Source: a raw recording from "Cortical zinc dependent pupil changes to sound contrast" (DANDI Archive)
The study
Awake head-fixed mice hear random-chord backgrounds of equal mean level but low or high contrast (narrow or wide spread of sound levels) while auditory cortex is imaged and the pupil filmed. Zinc signalling is tested by infusing the extracellular zinc chelator ZX1, or ACSF vehicle, into auditory cortex, and with mice lacking the vesicular zinc transporter ZnT3.

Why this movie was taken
It is one trial of many, not chosen for its content. Male ZnT3 wild-type mouse, 44 days old, right auditory cortex after ZX1. Two-photon, 5 frames/s, 170 frames, 0 to 33.8 s. Viral GCaMP6f (CaMKII promoter, mainly excitatory neurons) brightens as calcium rises. No sound 0-4 s; high contrast (40-70 dB) 4-14 s; low contrast (50-60 dB) 14-24 s; then no sound. Left: fluorescence. Right: dF/F against each pixel's 25th percentile, -6.4% (black) to +69.6% (white); field-wide mottling there can be depth shift. Authors' motion-corrected copy, smoothed over three frames, border cropped; bleaching uncorrected. Scale not recorded; view may be rotated or mirrored; eye not shown.

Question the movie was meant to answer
Does background sound contrast change pupil diameter, and does this depend on cortical synaptic zinc? For this clip: does fluorescence change during the trial, and where?

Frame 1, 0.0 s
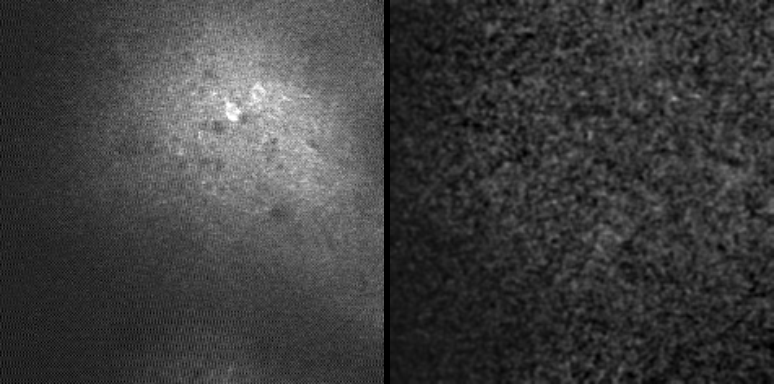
Excitatory neurons of the right auditory cortex are in the four silent seconds before the sound, and no single cell stands out as strongly active. These neurons carry GCaMP6f, so firing that lets calcium in through voltage-gated channels would brighten a cell within a few hundred milliseconds and fade more slowly. Two neighbouring cell bodies are bright in raw fluorescence yet not raised above their surroundings in dF/F, so their brightness probably reflects high indicator content or resting calcium rather than a current burst of spikes. The haze around them is mostly neuropil, the mesh of dendrites and axons, and it already sits about 10% above baseline, so the recording may open partway through a shared calcium rise. The small dark gaps are probably unlabelled cells or vessels. Weak signal away from this patch could mean sparse expression or poor light collection. The few faint specks in dF/F could be noise.

In other work, some glutamatergic terminals load zinc into vesicles through ZnT3 and release it with glutamate, where it restrains NMDA receptors and shapes the gain of sound responses. This mouse has ZnT3, but ZX1 should be mopping up the released zinc. The coming switch from high to low contrast tests how this circuit adjusts to the spread of sound levels; a single trial without vehicle cannot isolate zinc's role.

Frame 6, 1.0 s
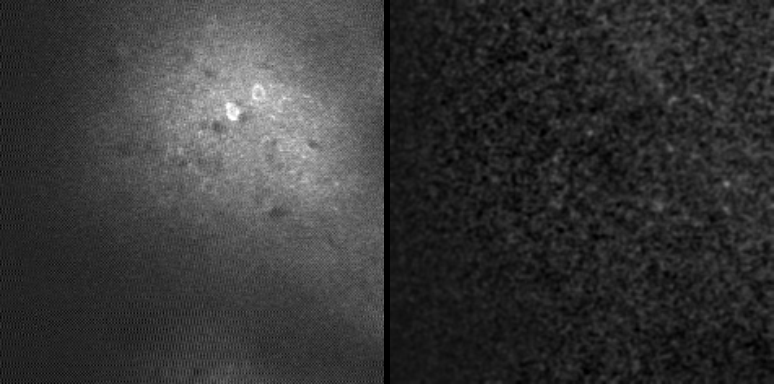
Without any sound yet, the neuropil goes through a brief shared rise and then settles. dF/F across the whole labelled patch reaches about 12% at 0.2 to 0.4 s and falls to about 5% by 1.0 s. Small spots and a short streak beside the bright cells stand out during the rise, then fade while staying in place. Such persistence makes them likely to be real dendrite or axon segments, so noise alone, which I offered earlier for the specks, is now less convincing.

Synchronous spontaneous input or spiking in many processes is the likeliest cause, since the fall over several hundred milliseconds suits GCaMP6f. The tissue hardly moves sideways, and the somata and dark gaps keep their pattern, so a depth shift is less likely for the field-wide part, though a small one could change which fine processes are sharp. The two bright somata rise no more than the neuropil around them. One appears as a ring, as expected when the indicator fills cytoplasm but stays out of the nucleus.

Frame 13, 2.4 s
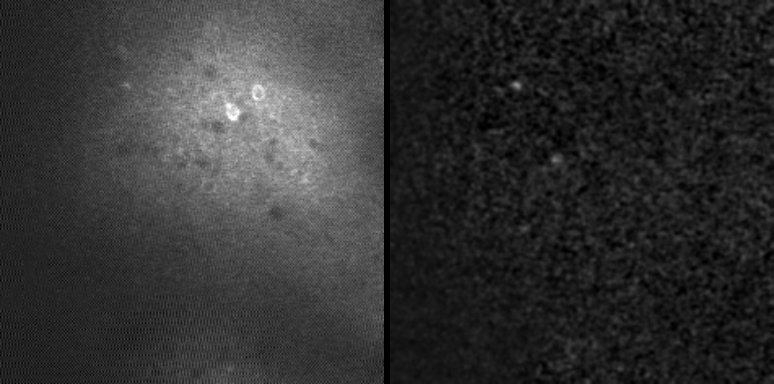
Local calcium activity probably continues in fine processes while the mouse still waits in silence. By 2.0 s a compact spot at the edge of the labelled patch has brightened in both raw fluorescence and dF/F. It is strongest around 2.2 s and still present at 2.4 s, while a second, fainter spot nearer the centre persists from about 1.2 s. Both are far smaller than the somata, so they are probably dendritic segments or axonal swellings, where synaptic input or a passing spike could admit calcium. They stand out as the surrounding neuropil settles lower, so a uniform rise cannot explain them.

Tissue movement may matter earlier in this stretch. At 1.4 to 1.6 s the field is displaced very slightly, a short process, probably a dendrite, appears attached to the brighter soma, and a faint patch beside that soma may be a neighbouring cell drifting into focus. By 2.0 to 2.4 s the tissue is back in place, so the bright edge spot is harder to blame on focus. The two bright somata themselves show no clear dF/F rise.

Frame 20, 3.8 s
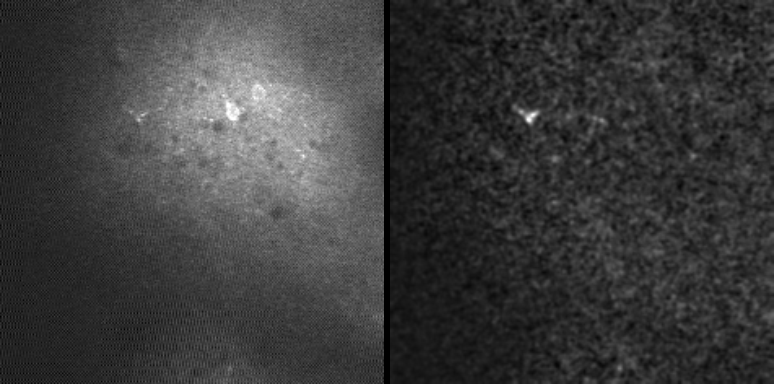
A branched neuronal process lights up in the last half second of silence as the whole neuropil begins to rise, probably because calcium enters many processes at once. The two earlier spots fade by 2.8 s and the tissue stays quiet until about 3.4 s, when faint beads appear at the edge of the labelled patch. By 3.6 to 3.8 s they have become a bright forked segment, probably a dendritic branch point, seen in raw fluorescence too. A thin streak near the brighter soma and several small spots rise with it, and neuropil dF/F climbs from under 2% to about 8%.

A spontaneous burst of shared input with local dendritic calcium fits this speed. The somata soften a little against the brighter neuropil, but they and the dark gaps keep their places, so a depth shift can be only a small part of it. The central spot also returns at 3.8 s. Because the rise begins at about 3.4 s, the chords marked at 4 s probably did not start it. Three-frame smoothing accounts for only about 0.2 s of lead, unless the sound mark itself runs slightly late.

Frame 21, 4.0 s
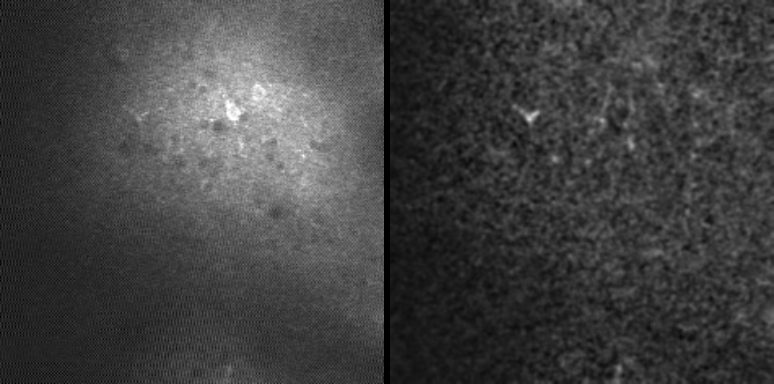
As the high-contrast chords begin, the neuropil of the excitatory network is near the crest of a shared calcium rise. Its dF/F reaches about 12% across the whole labelled patch, up from under 2% at 3.2 s. Because the climb began before the marked onset, the chords cannot be credited with all of it, but a sound-driven part cannot be excluded. In other trials of this dataset, field-wide steps at marked sound changes begin 0.2 to 0.4 s before the mark, so the marks may run slightly late.

The forked dendritic segment is already dimming, while the central spot persists. New thin streaks appear on either side of the brighter soma, with a compact spot just beyond it, also faintly visible in raw fluorescence; they are probably neighbouring dendrites. The brighter soma looks darker than its surroundings in dF/F mainly because it gains less than the neuropil, as a quiet cell with a high resting signal would. A slight tissue shift could add to this contrast, but the bright cells and dark gaps stay in place.

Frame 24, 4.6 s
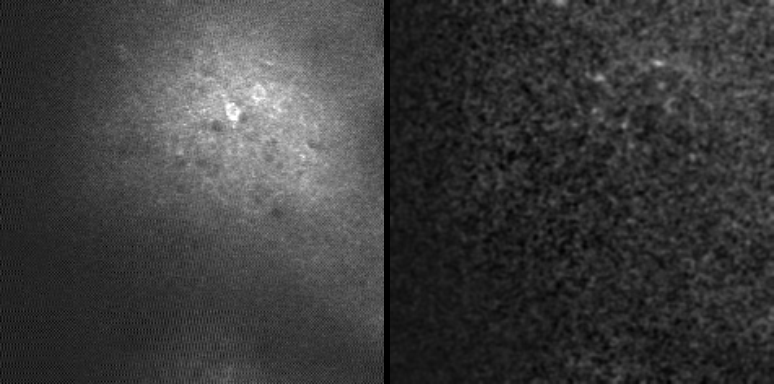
The excitatory network's shared calcium rise crests just after the chords start and is now fading. Neuropil dF/F peaks at about 12% at 4.2 s and falls to about 8% by 4.6 s, a decline that suits GCaMP6f. Part of this may be a sound-onset response, but the rise began about 0.6 s before the marked onset and a similar one opened the trial in silence, so one trial cannot separate them. Neither bright soma rises above its surroundings. In other work, ZX1 reduced responses of CaMKII neurons to 60-80 dB tones (PMC5876454), but without a vehicle comparison the size of this response cannot be assigned to ZX1.

Small processes take over from one another meanwhile. The forked dendrite is almost gone at 4.2 s, and the streaks flanking the brighter soma fade by 4.4 s, when two compact spots appear beyond the somata and a small arc beside the second soma. All three persist at 4.6 s. Local dendritic calcium, spontaneous or sound-driven, could light them. A small depth shift could also swap them, with the arc perhaps the edge of another cell, although the static cells and dark gaps change little.

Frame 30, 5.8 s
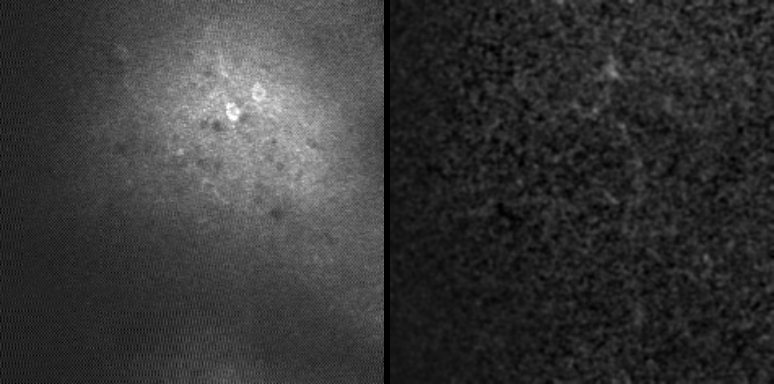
The excitatory network stays modestly active 1.8 s into the high-contrast chords. After its crest the neuropil eases from about 8% to 5% dF/F by 5.8 s, still above its level of under 2% before the rise, so some shared input probably continues, whether driven by the chords or not. No second wave appears, and neither bright soma rises above its surroundings.

Individual processes keep taking turns. The brightest spot beyond the somata lasts until about 5.4 s, and two points beside the brighter soma stand out from about 4.6 to 5.4 s. A second or so is long for GCaMP6f after one spike, so these sites probably receive repeated calcium entry. The arc fades by 5.2 s. A short oblique segment, probably dendrite, then appears away from the somata and weakens by 5.8 s.

As the spots fade, a tapered patch emerges beyond the brighter soma from 5.6 s, with a thin process in raw fluorescence at the same place, probably a dendritic branch point becoming active. The static cells and dark gaps keep their pattern, so a depth shift is possible but not needed to explain the exchange.

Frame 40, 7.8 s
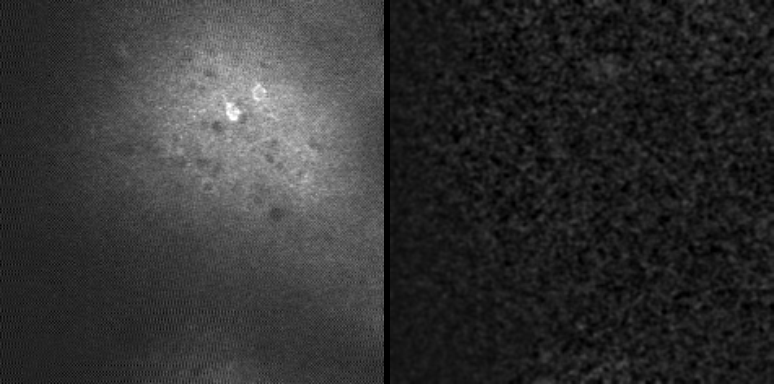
A single branched neuronal process beyond the brighter soma undergoes the clearest local signal change so far, while the shared activity of the excitatory network fades. Neuropil dF/F holds near 5% until 7.0 s and returns to under 2% by 7.8 s, although the high-contrast chords continue. The tapered patch sharpens into a bright fork by 6.2 s, also plain in raw fluorescence, so it is probably a dendritic branch point. It dips at 6.4 s, reaches its maximum at 6.8 to 7.0 s and almost vanishes by 7.8 s. A faint, broken line runs from it past the brighter soma, perhaps the same dendrite or a neighbouring one, but neither bright soma clearly rises in dF/F.

Two or more bouts of calcium entry, or a local dendritic event, could produce this double crest, with GCaMP6f fading as calcium is cleared. A small shift at 6.4 s, when a short process shows on the brighter soma, may cause the dip, and the fork looks blunter by 6.8 s, so focus probably shapes its outline. Its maximum comes almost three seconds after onset, so a simple onset response is unlikely, although later chords could have driven it.

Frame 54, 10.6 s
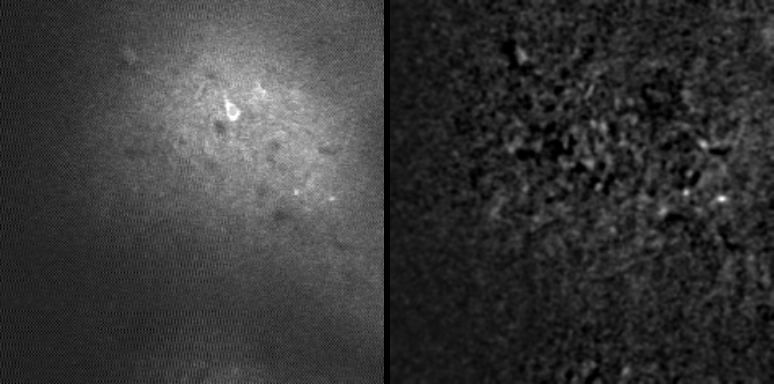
The excitatory neurons stay quiet for nearly two more seconds of high-contrast chords, and then the tissue moves as a new shared calcium rise begins. From 7.8 to 9.6 s the neuropil and both bright somata show no clear dF/F rise, so the continuing chords evoke no shared response in that stretch.

By 10.2 s fine mottling appears, and by 10.6 s bright and dark patches lie side by side across the labelled area. A faint cell far from the bright somata gains signal on one side and loses it on the other, as expected if it slid sideways. The second soma's ring almost vanishes while the brighter soma keeps its ring and short process, so depth has changed too, perhaps unevenly. Over the same half second the average neuropil climbs from about 1% to 6%, which shifting structures sideways would not produce, so movement-related input probably adds calcium.

Two compact spots, also bright in raw fluorescence, could be active dendrites or structures entering focus. The mouse probably moved: in other work, brief body twitches are followed by pupil dilation (PMC13326863), and this mouse's recorded pupil radius rises from 99% of its pre-sound mean at 8-10 s to 105% over 10-12 s.

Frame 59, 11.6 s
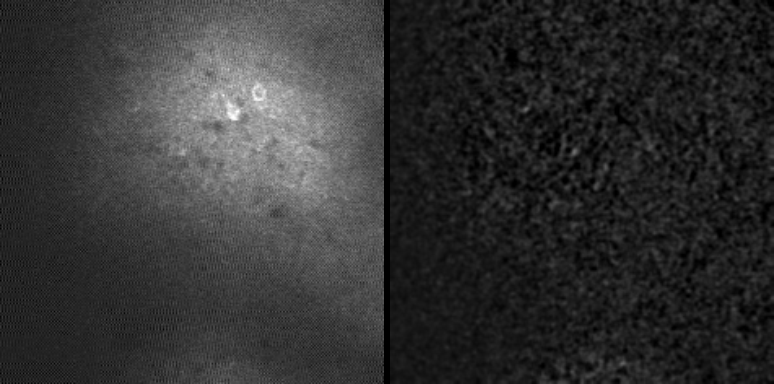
The cortex settles back toward its earlier position while a shared calcium rise passes through the excitatory network's neuropil. The patchy gains and losses in dF/F fade from 10.8 s, and the second soma, a dark ring in dF/F while out of focus, returns as a clear ring in raw fluorescence by 11.4 s. The brighter soma loses its open ring as the distant faint cell fades, as expected if the focal plane moved back. This reversal fits a brief movement of the mouse.

The neuropil follows a later course than the displacement. Its dF/F peaks at about 8% at 10.8 to 11.0 s, when the tissue is already returning, and is back near 2% by 11.6 s. That lag suits calcium entry driven by movement or arousal, with GCaMP6f fading afterwards, although changed focus could contribute.

The two compact spots do not follow one time course. One dims from 10.6 s, while the other peaks at 10.8 to 11.0 s and fades soon after 11.2 s. A brief calcium rise in a dendrite or axonal swelling could explain that later peak, but so could processes at different depths crossing focus in turn. The high-contrast chords continue unchanged, so no contrast switch caused this.

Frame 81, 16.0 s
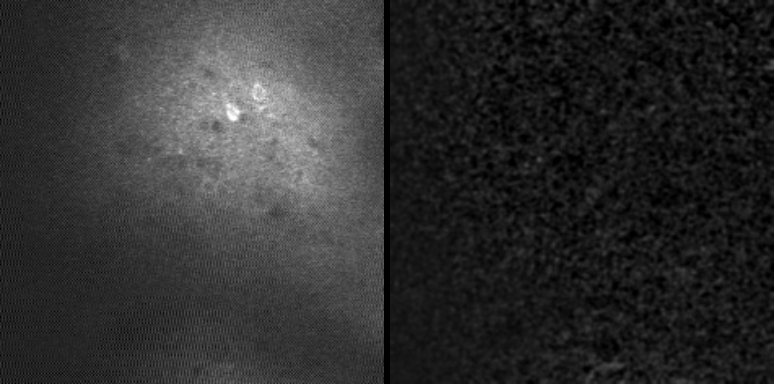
The excitatory network passes from high- to low-contrast chords at 14 s without a visible shared calcium response. The neuropil makes a small rise to about 5% dF/F at 13.4 s, but that begins near 13.0 s, is already falling at the switch and is gone by 14.6 s. It is more likely weak spontaneous or movement-related input than a response to low contrast. From 14.6 to 16.0 s the neuropil is at its lowest so far, and neither bright soma rises in dF/F.

A quiet switch is plausible because the mean level stays the same; only the spread of levels narrows. In other work, auditory cortical neurons adapt to contrast mainly by changing gain (PMC6230796), which could alter responses to individual chords without shifting average calcium much. This trial cannot show whether that happened, or whether ZX1 affected it.

The recorded pupil radius averages 119% of its pre-sound mean over 12-14 s and 118% over 14-16 s. The dilation therefore preceded the switch, and probably followed the earlier movement rather than the change in contrast.

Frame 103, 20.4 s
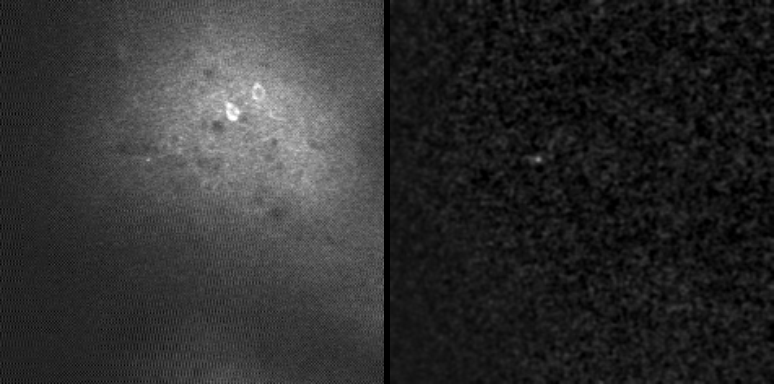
A single tiny neuronal site, well away from the bright somata, brightens and stays bright for about three seconds, while the excitatory population remains nearly quiet under the low-contrast chords. The site is faint at 16.0 s, returns at 17.4 s as the neuropil makes a weak rise of about 3% that peaks at 17.8 s, and then outlasts it. It is bright at 18.2 s, strongest around 19.0 s, weaker near 20.0 s and gaining again at 20.4 s, in raw fluorescence too. It looks slightly drawn out along a thin line late on, so it is probably an axonal swelling or a spot on a dendrite.

GCaMP6f would fade sooner after one spike, so repeated calcium entry is the likely cause, and the waxing and waning supports that. The somata and dark gaps hold still throughout, which makes local activity a better explanation here than in earlier episodes. A small hooked process beyond the second soma shows only near 19.6 to 20.0 s, so its cause is unclear.

The peak comes about five seconds after the contrast switch, so it is unlikely to be a direct response to the switch.

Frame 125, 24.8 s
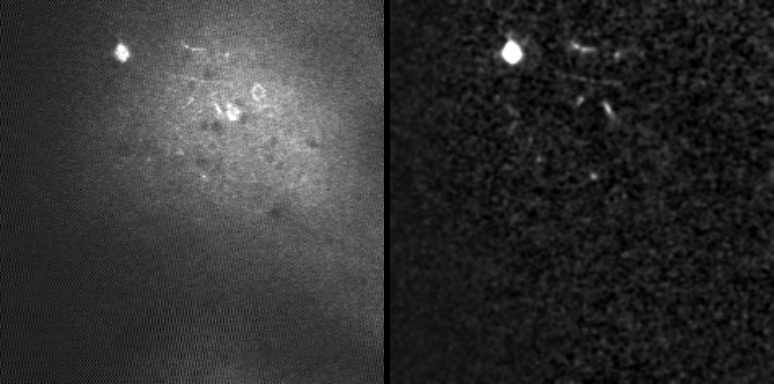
A single excitatory neuron, the distant faint cell noted earlier, becomes strongly active late in the low-contrast chords. Its soma starts to brighten at 23.0 s, and by 23.4 s the soma and short dendrites are bright. A long, branching process running toward the two bright somata lights up with it from 23.2 s and is probably its dendrite, although no join is visible. The soma reaches a plateau by 23.8 s and is only beginning to dim at 24.8 s. This probably reflects a burst of spikes and repeated calcium entry. The bright somata and dark gaps barely change, so a depth shift cannot readily explain it.

The long process peaks at 23.6 s, halves by about 24.2 s and has nearly vanished by 24.8 s, as expected if a thin dendrite clears calcium quickly. Meanwhile other short segments appear, one of them right beside the brighter soma. They may be parts of the same arbor or other cells becoming active; a small focus change could contribute.

The rise precedes sound offset at 24 s, so offset did not trigger it. A low-contrast chord or spontaneous input could have. The neuropil stays flat. The small site noted earlier peaks again at 21.0 s, fades by 22.4 s and flashes once more to 23.4 s.

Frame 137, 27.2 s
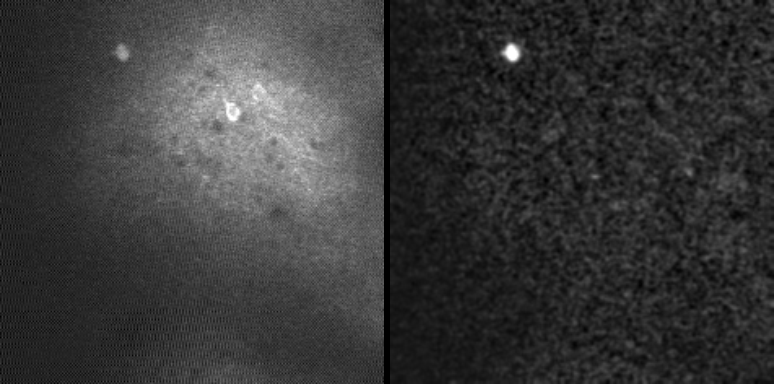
The strongly active neuron is recovering in the silence after sound offset, probably because its main burst has ended and pumps are clearing calcium. Its soma does not dim evenly: raw fluorescence falls to 25.4 s, recovers slightly to 25.8 s, then falls again to about a third of its peak rise by 26.8 s and levels off, while its dF/F centre stays clipped at the display maximum. A small second bout of firing could cause that pause. A decline over more than two seconds is slow for GCaMP6f after one spike, so it fits a large calcium load with some continued firing.

The thin segments are nearly gone by 25.6 s, well before the soma. Thin processes can clear calcium faster because they have more membrane per volume. A compact spot away from the somata peaks at 25.4 s, weakens, and peaks again near 26.6 s, as expected from repeated calcium entry.

At 26.6 to 26.8 s a ring-like profile, probably another cell, and a short process appear beyond the second soma. Both are largely lost by 27.2 s as the second soma blurs, so a depth shift probably contributes. The neuropil, flat since offset, lifts from about 1% to over 5% between 26.8 and 27.2 s. No shared offset response is evident.

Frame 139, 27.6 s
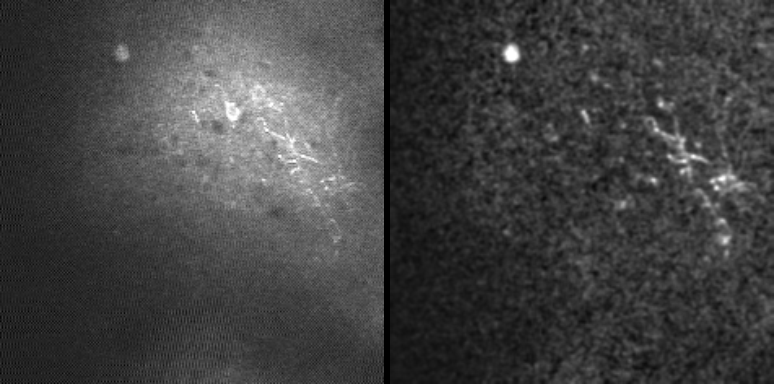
A large, branching arbor becomes active in silence together with the strongest shared neuropil rise so far, probably because one neuron whose soma is not in view fires a burst or a dendritic calcium spike during a wave of network input. Only a faint trace of the arbor is present at 27.2 s, but by 27.4 s a forked process beyond the second soma and a cluster farther out brighten together. By 27.6 s they are sharper and joined by a beaded branch, all plain in raw fluorescence. Spikes spreading back through dendrites could admit calcium along their length nearly at once, although three-frame smoothing blurs the onset. Neuropil dF/F rises from about 5% to 11% over the same 0.4 s, across the whole labelled patch.

The strongly active neuron stays on its slow decline on the opposite side of the bright somata, so this is probably a different cell. Neither bright soma rises above its surroundings. The second soma blurs and a short process appears on the brighter soma, so a small depth shift probably helps reveal the arbor. Sound ended 3.6 s earlier, making spontaneous or movement-related input likelier than an offset response. The pupil, at 98% of its pre-sound mean over 26-28 s, shows no dilation with it.

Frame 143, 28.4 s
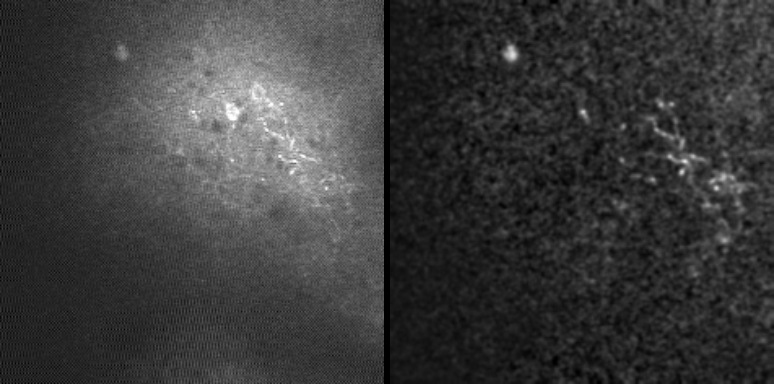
The neuron that owns the branching arbor is probably ending its burst, with pumps and exchangers now clearing calcium from its dendrites. The arbor is brightest at about 27.8 to 28.0 s, then dims along all its branches by 28.4 s, in raw fluorescence too. Its branching pattern stays largely in place as it fades, which strengthens the case for a real calcium event, with less of the signal owed to refocusing than I suggested. The central fork, the outer cluster and the beaded branch all keep roughly 60 to 75% of their peak at 28.4 s, as expected if one event filled them all.

The neuropil rises with the arbor, to about 14% at 27.8 s, and halves by 28.4 s. It spans the whole labelled patch, so many other processes probably shared the input, although the arbor's own unresolved branches could add to it.

The strongly active neuron keeps recovering: its dF/F centre is no longer clipped by 28.4 s, more than four seconds after its burst, consistent with a large calcium load or lingering firing.

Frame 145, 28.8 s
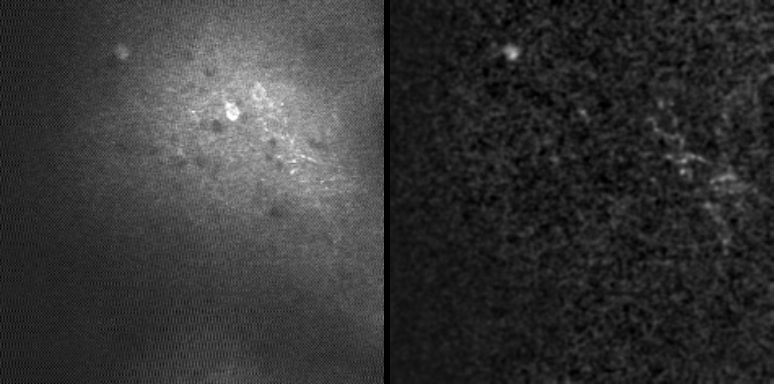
The neuron that owns the branching arbor keeps clearing calcium from its dendrites, and nothing in the silence re-excites it. Its branches dim together between 28.4 and 28.8 s while the central fork stays in place. One second after the peak near 27.8 s, somewhat more than half of the signal is gone, a plausible decay for GCaMP6f after a short burst and faster than in the strongly active neuron's soma. That neuron dims only slightly further, and the short segment beside the brighter soma nearly fades.

The last step is probably not clearance alone. By 28.8 s the outer cluster has lost its beads and become a smooth arc, and the brighter soma is more compact with less of its short process. A small shift back in depth would explain these shape changes and would exaggerate the apparent speed of decay. The neuropil settles from about 7% to 4% as well, at the same pace as the arbor, which suits the end of a shared calcium rise.

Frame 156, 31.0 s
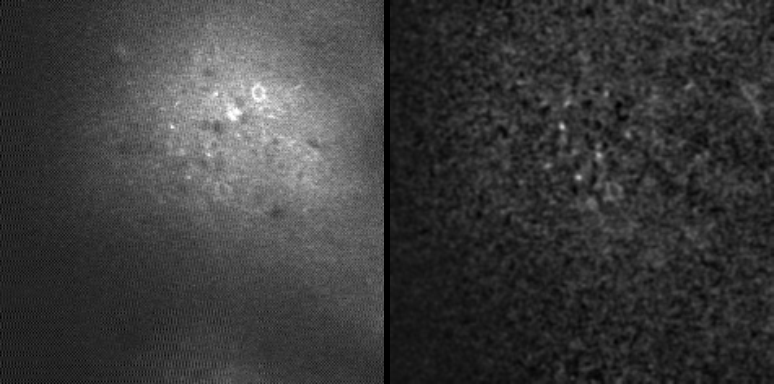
A group of processes that flickered at 26.6 to 27.0 s becomes active again, more strongly, as the arbor finishes recovering, probably through a spontaneous burst in one neuron or in a few that share input. The arbor is almost gone by 29.2 s. By 29.6 s the same short oblique segment beyond the second soma, probably dendrite, reappears with the cluster farther out and a thin branch. They peak together around 30.0 s, also in raw fluorescence, and fade by 31.0 s. This rise and decay suit GCaMP6f after a short burst, and the bright somata change only modestly up to 30.6 s, so calcium entry is likely. Sound ended over five seconds earlier, making an offset response unlikely.

The neuropil, near 4 to 5% until 30.6 s, climbs to about 8% at 31.0 s as scattered spots light up across the patch, so another shared rise probably begins. The tissue also slides slightly at 30.8 to 31.0 s. The brighter soma loses its ring as the second soma's sharpens, and dark gaps and a ring-like profile appear, so a depth shift probably reveals some of these structures. It probably also hastens the apparent loss of the strongly active neuron, which had been dimming slowly.

